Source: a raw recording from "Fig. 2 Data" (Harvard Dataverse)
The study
The project concerns how long fluorescent proteins take to mature in living cells. In this experiment (2014-02-16), live bacteria (E. coli, inferred) were imaged in linear tracks of an agarose microfluidic chip, in M9-based medium at a logged 34.5 (°C inferred).

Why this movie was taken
It is one of 20 track crops from five fields. Three strains share the chip: mut1 and mut2 (inferred GFPmut1 and GFPmut2) and MG (inferred non-fluorescent parent, autofluorescence control). This is mut2, field 1, track 2; promoter not recorded. The track is 100 µm long and 1.2 µm deep, with flow gutters at its ends (layout inferred). Top panel: phase contrast, cells dark. Bottom: GFP channel, brighter means more signal, including autofluorescence. 40x objective, 0.099 µm per pixel. 330 frames, every 3 min (minutes inferred), 0 to 987 min. No stimulus or medium switch is recorded. Fluorescence is lightly smoothed and each frame's off-track median background subtracted; contrast is fixed, with no bleaching correction. Uneven background glow may remain, and loose cells outside the track may be another strain.

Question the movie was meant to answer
How do growth, division and GFP-channel signal behave over time in cells of this track, and does signal differ between cells?

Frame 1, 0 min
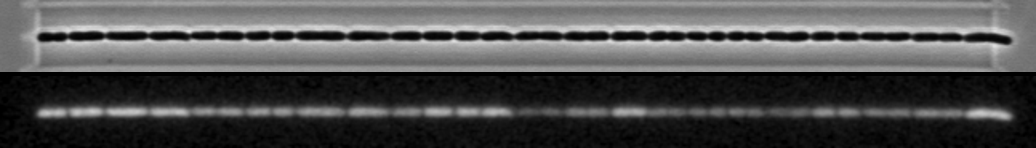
These rod-shaped bacteria, inferred to be E. coli, form a single-file population in an agarose track, where nutrients diffuse in and each cell can elongate only along the line. In such tracks, cells lengthen, build a septum at mid-cell and split into two sisters that stay adjacent. Growth therefore pushes the file outward, and cells leaving the ends are swept off by flow, so the lineages nearest the centre tend to persist. GFPmut2, the inferred reporter, must fold and form its chromophore before it glows. In other work it matures within minutes and is stable, so its level mainly reflects synthesis balanced by dilution through growth and, under imaging, bleaching. The movie will show whether that balance holds and how far cells differ.

The track is already full, with roughly 25–30 cells, mostly about 3–4 µm long, packed end to end; shallow notches in some are probably developing septa. One end cell already extends past the track mouth, consistent with outward pushing. GFP-channel signal varies several-fold, and similarly bright or dim cells often sit in runs, perhaps because relatives inherited similar protein pools. How much of the dimmest signal is autofluorescence cannot be told here, and one frame cannot establish growth rate.

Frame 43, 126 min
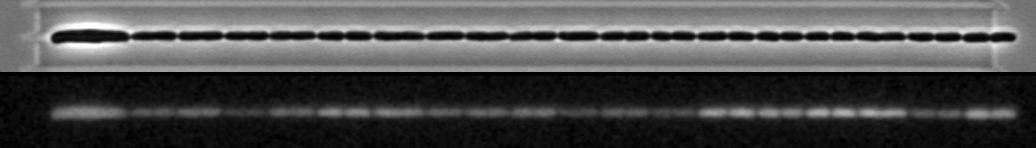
The file is now growing mostly toward one mouth, because an enlarged cell appears to plug the other. The population keeps turning over: end cells disappear while growth and division keep the track at roughly 25 cells. One cell became noticeably thick by 84 min as it was carried outward. It then stayed at the mouth and lengthened from about 5 to 8 µm without visible separation, so its wall growth continues while division is delayed. Thickening suggests a disturbed wall or division programme, but the cause cannot be told here.

From 105 to 126 min, a run of bright cells moved far toward the opposite mouth and lengthened about 1.6-fold, consistent with doubling near half an hour if I match them correctly. They stayed bright despite this dilution, so they are probably making new GFP. The enlarged cell is not exceptionally bright. My earlier expectation that central lineages persist fails with one end blocked: cells beside the plug now have the advantage.

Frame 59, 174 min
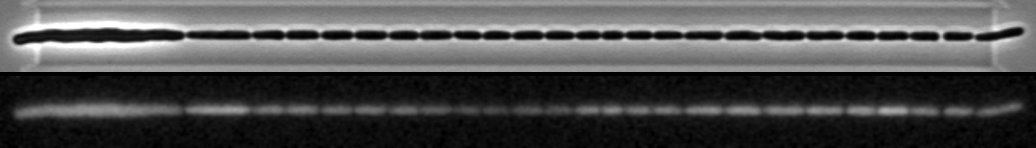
The enlarged cell is filamenting: it keeps building wall along its sides without completing division. It lengthened steadily from about 8 to 17 µm in 48 min, doubling roughly every 42 min, and is about half again as wide as its neighbours, tapering toward both ends. Its outline now undulates, but no separation is visible. Its GFP brightness held roughly steady, so protein synthesis has kept pace with the added volume. Blocked septum assembly, perhaps from DNA damage or a wall defect, is a guess.

The plug is not fixed, as I implied: its outer pole now protrudes from the mouth while its inner pole pushes the file the other way. Its nearest neighbours, sisters separated by 135 min, each lengthened about 2.3-fold by 174 min, supporting a doubling time near 30–35 min. One has divided, while the other has reached about 6.5 µm and brightened, so its GFP production probably outran dilution. The bright run near the open mouth had been expelled by 150 min, so selection here follows position, not brightness.

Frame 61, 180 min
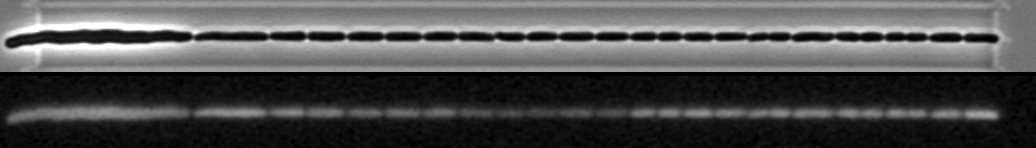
Growth continues to turn over the file at the open mouth: one cell is gone by 177 min and two more by 180 min, leaving the brightest of that group as the end cell, next in line to leave. Measured from the filament to this bright cell, the intervening file lengthened about 11% in 6 min, implying a doubling time near 40 min. Near that mouth, at least two notched cells now show clear mid-cell clefts with gaps in GFP signal, so their septa are completing and pairs of sisters replace part of the loss.

The filament also grew about 10%, to roughly 18–19 µm, its poles advancing similarly outward and inward. It therefore makes envelope at nearly the file's rate, which supports a specific division defect over slowed growth. Its bright neighbour has reached about 7.5 µm undivided, so division is late there too, though not necessarily blocked. The sharp border between dim and bright runs travelled intact, as expected if GFP stays within each lineage.

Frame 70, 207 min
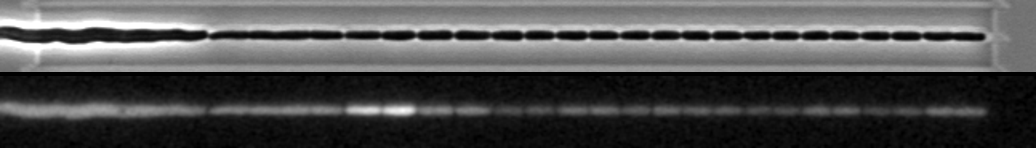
One lineage is now accumulating GFP much faster than growth dilutes it. The second cell inward from the plug was unremarkable at 180 min, visibly brighter by 186, then doubled from about 3.6 to 7 µm while brightening further. By 204–207 it had divided into two similarly bright sisters, as expected when cytoplasmic GFP is partitioned at septation. Roughly doubled brightness in doubled length implies about fourfold more fluorescent protein, so probably a burst of synthesis; its neighbours do not follow, arguing against a shared nutrient or illumination change.

The undivided cell beside the plug reached about 13–14 µm and dimmed only slightly, so its growth continues and GFP production almost keeps pace with dilution; I now regard it as a second filament, though it stays slim. The giant filament shows a narrow, persistent GFP gap from 198 min, about 8–9 µm from its inner pole, so my suspected division block may be incomplete; separation is unproven. File growth has meanwhile expelled most of the bright run at the open mouth.

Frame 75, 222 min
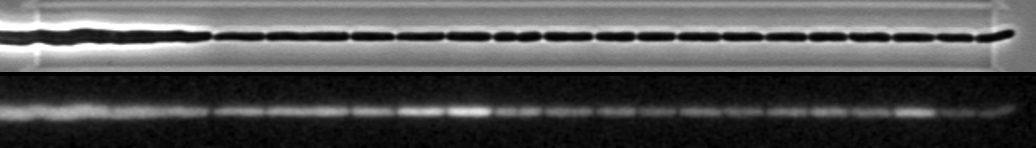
The slim cell beside the giant filament has resolved its delayed division, splitting into three by about 210 min: two end cells near 4–4.5 µm and a middle one of 6–7 µm. I was premature to call it a second filament. Septa near its quarter positions suggest that mid-cell failed or lagged while the flanking sites worked.

Elsewhere the file elongated about 1.35-fold in 15 min (doubling near 34 min), yet I see almost no other completed divisions. Six cells left the open mouth, so the remaining ones are fewer and longer; one near the middle is now notched.

The bright sisters each lengthened about 1.4-fold and dimmed only modestly, so GFP synthesis probably continues, though below its burst rate. Nearer the mouth, another cell brightened while elongating and its probable sister did not, so expression can diverge after division.

The giant filament's inner pole advanced under 0.5 µm; it either slowed or extended mainly outward, beyond view. Separation remains unproven.

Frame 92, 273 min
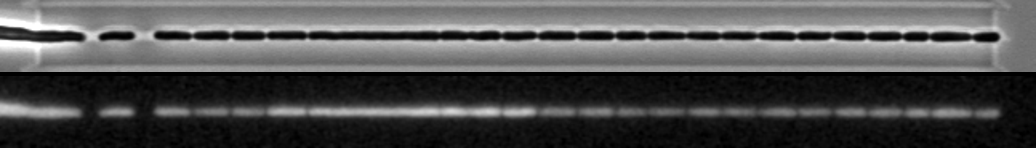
The plug has let go, so the file can now grow toward both mouths. The giant filament's inner pole stalled, drew back by under 1 µm by 264 min, slid about 7 µm outward by 267 and some 12 µm by 273. Its four small neighbours followed, and empty gaps beside the nearest one suggest flow pulled the filament faster than growth could refill the track. Before release it formed a phase-bright pocket that excluded GFP and came and went: small at 243–249 min, almost closed at 252, nearly 2 µm long and across the whole filament at 255, closed again by 258, and small once more at 264. At 255 the filament's GFP signal rose about 40% and its inner pole retracted slightly, then both recovered within 3 min, while neighbouring cells did not change. That suggests cytoplasm that briefly shrank from the wall, concentrating its GFP, then refilled, perhaps at a faulty septum or leaky site; the retained GFP argues against lysis.

I was wrong to dismiss slim filamentation: the middle daughter grew from 8.5 to about 22 µm by 264 min, doubling every 30 min, and brightened by 240, so GFP synthesis outran dilution. By 273 it had cut off short cells near its ends while a core of about 13 µm remained undivided. Its growth is therefore normal, its division capacity partly restored, and septation again favours sites near the poles.

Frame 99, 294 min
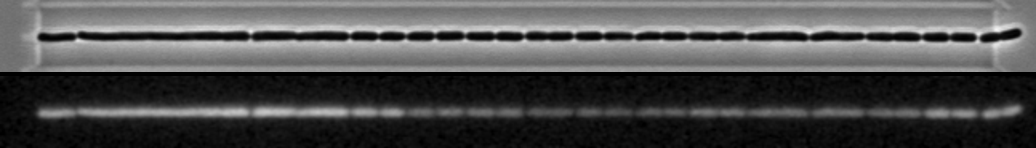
The track is now open at both mouths, and growth carries most of the file toward the newly cleared one. The giant filament was still in the mouth at 276 min and gone by 279. The four small cells behind it, then a brighter daughter of the slim filament, were lost by 294, while only two cells left opposite.

The slim filament's core keeps growing: from about 13.5 µm it reached 17 by 282, cut off a cell of roughly 3.6 µm at its outer end by 288, and regrew to about 18 µm. Including that daughter, it lengthened about 1.6-fold in 21 min (doubling near 31 min) while brightness fell little, so GFP synthesis nearly matches dilution. Its septation again favours a near-pole site, perhaps because DNA occupies the interior and blocks assembly there; nucleoids are not visible.

The dim cells inward grew just as fast and mostly divided into short sisters, so low GFP signal marks no growth defect. The filament, now second from the mouth, may soon be expelled or become another plug.

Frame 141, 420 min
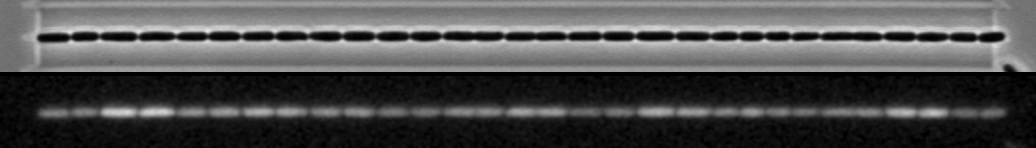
Two open mouths have turned this track into a lineage bottleneck: growth pushes cells out both ways, so only descendants of the cells nearest the middle remain. At the earlier doubling time of 30–35 min, 126 min allows about four doublings, so today's file probably descends from only two or so of the cells present at 294.

The slim filament did not become a lasting plug: as it slid out between 297 and 306 min it cut off one more inner-end cell of about 3–4 µm, so septation near an end continued until it left. I see only ordinary rods since, so filamentation left with its lineage. Cell counts went from about 21 longer cells at 315 to roughly 30 short ones at 357, back to about 21 at 378 and near 30 at 420. Such swings suggest close relatives divide partly in step.

GFP signal nonetheless still differs several-fold, often in similarly bright adjacent pairs, probably sisters. Close relatives therefore seem to regenerate expression differences within a few generations. The absence of steady dimming implies that synthesis replaces losses to dilution and bleaching.

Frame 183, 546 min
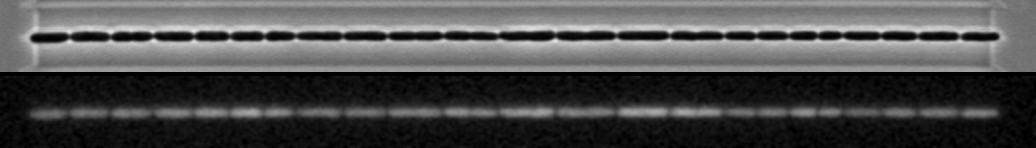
Growth is replacing the file with descendants of one bright pair, showing how quickly two open mouths narrow ancestry. If my matching is right, one moderately bright cell near the middle divided around 432 min, and its two daughters brightened while elongating until about 468, so GFP synthesis outran dilution. They became four cells by 468, eight by 495 and about sixteen by 531. Their combined length rose some sevenfold from 441 to 525, a doubling time near 30 min, so growth remains fast. Most cells at 546 probably belong to this family.

High GFP then faded unevenly: by 525–546 its members span dim to moderate, with one branch near mid-track staying brighter than its cousins. Dilution without synthesis would have dimmed the family about sevenfold from 441, but its average fell only about 1.4-fold, so synthesis continued close to replacement. Position again outweighed brightness, since other bright pairs near a mouth were expelled. Counts still swing, to roughly 27 short cells at 483 and about 23 longer ones now, consistent with partly shared division timing. No filaments reappeared.

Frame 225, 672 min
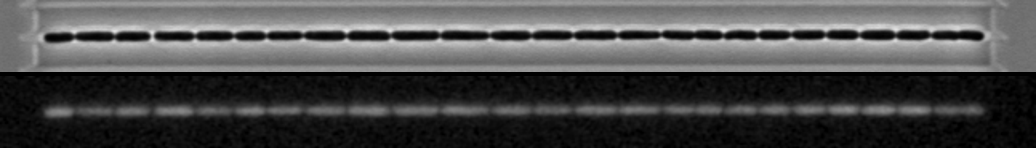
The file keeps renewing itself at about the same pace while high GFP expression comes and goes within lineages. By 567 min, two pairs of neighbours, each probably sisters, stood out as bright; each became about four cells by 588. The better-followed family, nearer one mouth, lengthened about 2.8-fold from 567 to 609, a doubling time near 28 min, yet dimmed less than that dilution predicts, so its cells probably kept making GFP. Growth then carried most of both families out.

Expression also diverged quickly: if I match them correctly, two neighbours of modest, slightly different signal at 588 gave a clearly bright pair beside a dim pair by 609. Noisy gene expression or unequal partitioning could start such differences, but brightening during elongation requires new synthesis.

By 672 the cells are more uniform and mostly dim to moderate, probably because the brightest lineages left or diluted. About four doublings fit this interval, so today's roughly 25 cells probably descend from one or two present at 546. No filaments returned.

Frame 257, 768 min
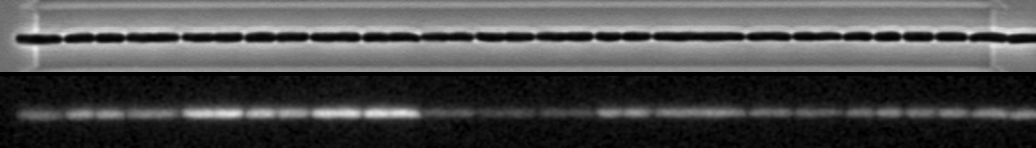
One lineage has switched into a burst of GFP synthesis, rebuilding the wide expression range that had narrowed by 672 min and stayed narrow until about 720. If my matching is right, a single cell of about 7.5 µm near the middle, only slightly brighter than its neighbours at 720, became two clearly brighter sisters by 735 and four bright cells by 753. Their combined length rose about 3.3-fold by 768, a doubling time near 28 min. Brightening through that dilution requires production well above replacement, so strong expression carries no visible growth cost here.

Heredity of this state is loose: one of the four granddaughters has since dimmed and divided into a moderate pair while the others stay bright. The cells directly alongside kept growing but dimmed, so their synthesis lags dilution; this sharp border argues against a shared medium or illumination change. Promoter bursts or plasmid copy-number noise are guesses.

Elsewhere one cell has reached about 9 µm without clear separation, so its division looks late.

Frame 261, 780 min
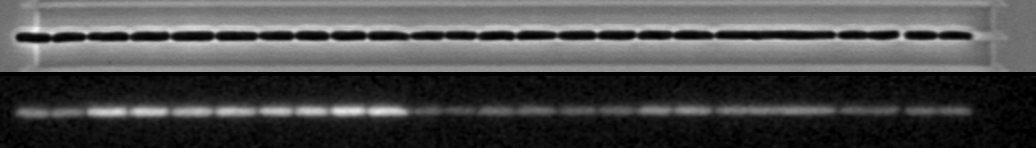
The bright lineage is dividing while GFP synthesis largely keeps pace: by about 777 min its dividing cells have separated, leaving eight distinct rods including the moderate pair. The family lengthened about 1.33-fold in 12 min, a doubling time near 29 min, and the six dim cells beside it grew almost as fast. Its brightness is evening out, as the moderate pair now nearly matches two of its dimming cousins, so production continues unevenly after the burst.

The overdue cell grew from about 9.5 to 12.5 µm (doubling near 30 min) without clear separation or dimming. It is filamenting, with division decoupled from growth and protein synthesis. I was wrong to say filamentation left with its earlier lineage; it has evidently arisen again here.

Growth expelled about eight cells through the two mouths. The border between bright and dim runs barely moved while the bright family's outer edge advanced some 10 µm, so cells flanking that border are best placed to persist.

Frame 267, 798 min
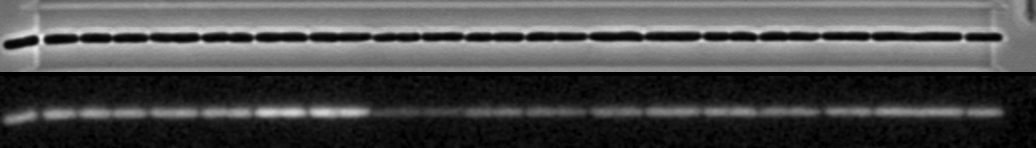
The filament is regaining division without slowing growth. It cut off an inner-end cell of about 4 µm by 783–786 min and an outer one by 795, leaving a core near 9 µm that may be notched. The three together lengthened about 1.5-fold in 18 min (doubling near 31 min) with little dimming, so GFP synthesis nearly matches dilution. Near-pole septation repeats the earlier slim filament's pattern, making it a likely recovery route.

The bright family's burst is fading. Its four innermost cells also lengthened about 1.5-fold; the two nearest the dim border dimmed modestly, while the others fell to moderate signal. Farther out, two members left the mouth and two others divided into sister pairs by 795. The dimmest pair beside the border kept elongating and faded toward background, so it probably makes little GFP.

I misjudged which cells would persist: the border drifted about 4 µm toward the bright family's mouth, so the nearly stationary dim-to-moderate cells at mid-track are better placed.

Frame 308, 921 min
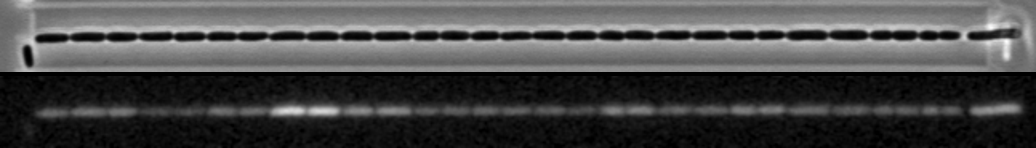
Growth has replaced nearly the whole file, and a new burst of GFP synthesis has arisen in one branch of it. The earlier burst left with its family: its two innermost members at 798 min became four bright rods at the mouth by 819, lengthening about 1.7-fold, and all were gone by 840. The filament's family also left, and only ordinary rods remain. Roughly four doublings fit this interval, so today's 30 or so cells probably descend from one or two present at 798.

By 879 expression looked fairly even. If I match cells correctly, one moderate rod of about 5 µm then gave two unequal sisters by 900. By 921 the brighter sister had become a bright pair and the other a moderate pair. Together they lengthened about 2.6-fold in 42 min (doubling near 30 min), so brightening through that dilution needs new synthesis, again without visible growth cost. Recurrence in different branches suggests transient, partly inherited expression states rather than a fixed high-GFP lineage; the trigger is unknown.

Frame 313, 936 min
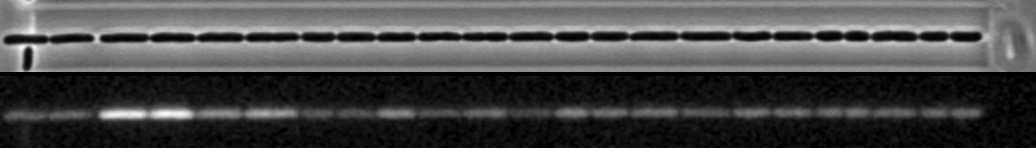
The GFP burst is still building in the bright sister pair: together they lengthened about 1.36-fold in 15 min (doubling near 34 min) yet became brighter. Growth alone would have dimmed them by about a quarter, so synthesis still exceeds dilution. Their moderate cousins lengthened about 1.45-fold with little change in signal, so they mainly replace what growth dilutes. The two branches therefore keep separate expression levels at similar growth rates.

The file is in an elongation phase. I can confirm only one new separation, nearer the opposite mouth, while five cells left beyond the bright pair and three at the other end. That leaves about 23 longer rods, from about 30 at 921 min, again consistent with partly shared division timing.

Growth carried the bright pair about 16 µm outward, to third and fourth from the mouth. Cells roughly three-quarters of the way toward the other mouth barely moved, so their moderate-signal lineages are better placed to persist.

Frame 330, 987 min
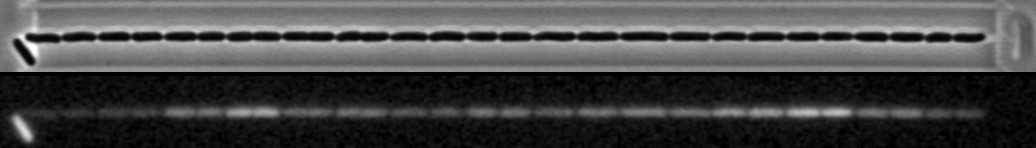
GFP synthesis has risen in two separate lineages while the earlier burst has been lost to position: the inner bright cell had divided by 945 min, the bright sisters were gone by 954 and their moderate cousins by 960. If my matching is right, two moderate rods at 936, one just inward of mid-file and one nearer the opposite mouth, each became four cells by 987, lengthening about 3.3-fold (doubling near 29–30 min). In the mid-file family the first two sisters diverged: one brightened by 972 while the other fell back, and each passed its state to both daughters. In the other family both sisters roughly doubled in brightness by 963; then one branch dimmed to moderate, still above its founder, while the other stayed bright. Brightening through that dilution needs strong synthesis, but both bursts have eased since about 970, supporting transient, partly inherited expression states.

The whole file, about 26 ordinary rods, probably descends from roughly seven cells present at 936, including those predicted to persist. After 16 hours, growth shows no slowing and signal no progressive dimming, so synthesis continues to replace losses.

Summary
Rod-shaped bacteria, inferred to be E. coli, elongate, divide and push one another outward in a single-file track, so position decides which lineages remain. The file doubled about every 37 min in the first 90 min, every 29–31 min from 540 to 810 and every 32 min at the end. From about 84 min, one cell thickened and filamented, plugging one mouth; it widened as it grew, its length doubling about every 42 min. A slim filament arose beside it around 210 min. The plug was lost by 279 and the slim filament by 306, still cutting off an end cell as it left. With both mouths open, only descendants of cells near the middle stayed, and the file was replaced about every four doublings. A third filament appeared near 768–780 and recovered division by cutting off end cells by 795.

GFP behaved as a protein made and then diluted by growth. Some lineages brightened while elongating (186–207, 430–468, 720–768, 879–936, 936–970 min), which requires new synthesis. Their descendants later dimmed, diverged or were expelled, so brightness did not secure persistence.

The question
The movie largely answers it. Growth and division are clear: cells kept doubling about every half hour without lasting slowing, division was partly in step among relatives, and three filaments show that it can lag growth (207, 273, 780). GFP-channel signal clearly differs several-fold between cells (0, 207, 420, 780, 987), often in runs of relatives, and it rises and falls within lineages. No sustained population-wide dimming is evident. Bright and dim neighbours grew at similar rates. The non-fluorescent MG track of the same field gives only about a seventh of this track's median signal, and even the dimmest cells here are at least about twice as bright, so the differences are mainly GFP; MG cells doubled at a comparable 29–38 min. Lineage matches between frames are mine and sometimes uncertain. Maturation time cannot be measured because synthesis was never stopped.

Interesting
First, GFP bursts are partly inherited. Bright states passed to daughters and granddaughters, then faded (430–546, 720–798, 936–987), while adjacent lineages did not follow. Promoter switching or plasmid copy-number noise could explain this. I am confident of the bursts, not their cause. A chromosomal reporter, or a second colour from an independent promoter, would separate these sources.

Second, filaments regained division by septating near their ends (264–273, 288, 297–303, 783–795) while growing at normal rates. In E. coli, chromosomes and the Min system both restrict where septa form (PMC3956765); nucleoids filling the interior could leave the ends favoured. I am fairly sure of the pattern, from few cases. Imaging FtsZ with a DNA label, plus an SOS reporter for a damage trigger, would test it. Thickened cells also appear in the MG track, so GFP is not needed for thickening.

Third, the thick filament repeatedly opened and closed a phase-bright, GFP-excluding pocket (243–264 min). At 255 the pocket spanned the filament and GFP signal jumped about 40% in that cell alone, then both reversed within 3 min. Brief plasmolysis from a leak or failed septum would fit; I am unsure. Membrane and periplasmic labels would show whether the inner membrane had retracted, and a permeability dye whether it leaked.

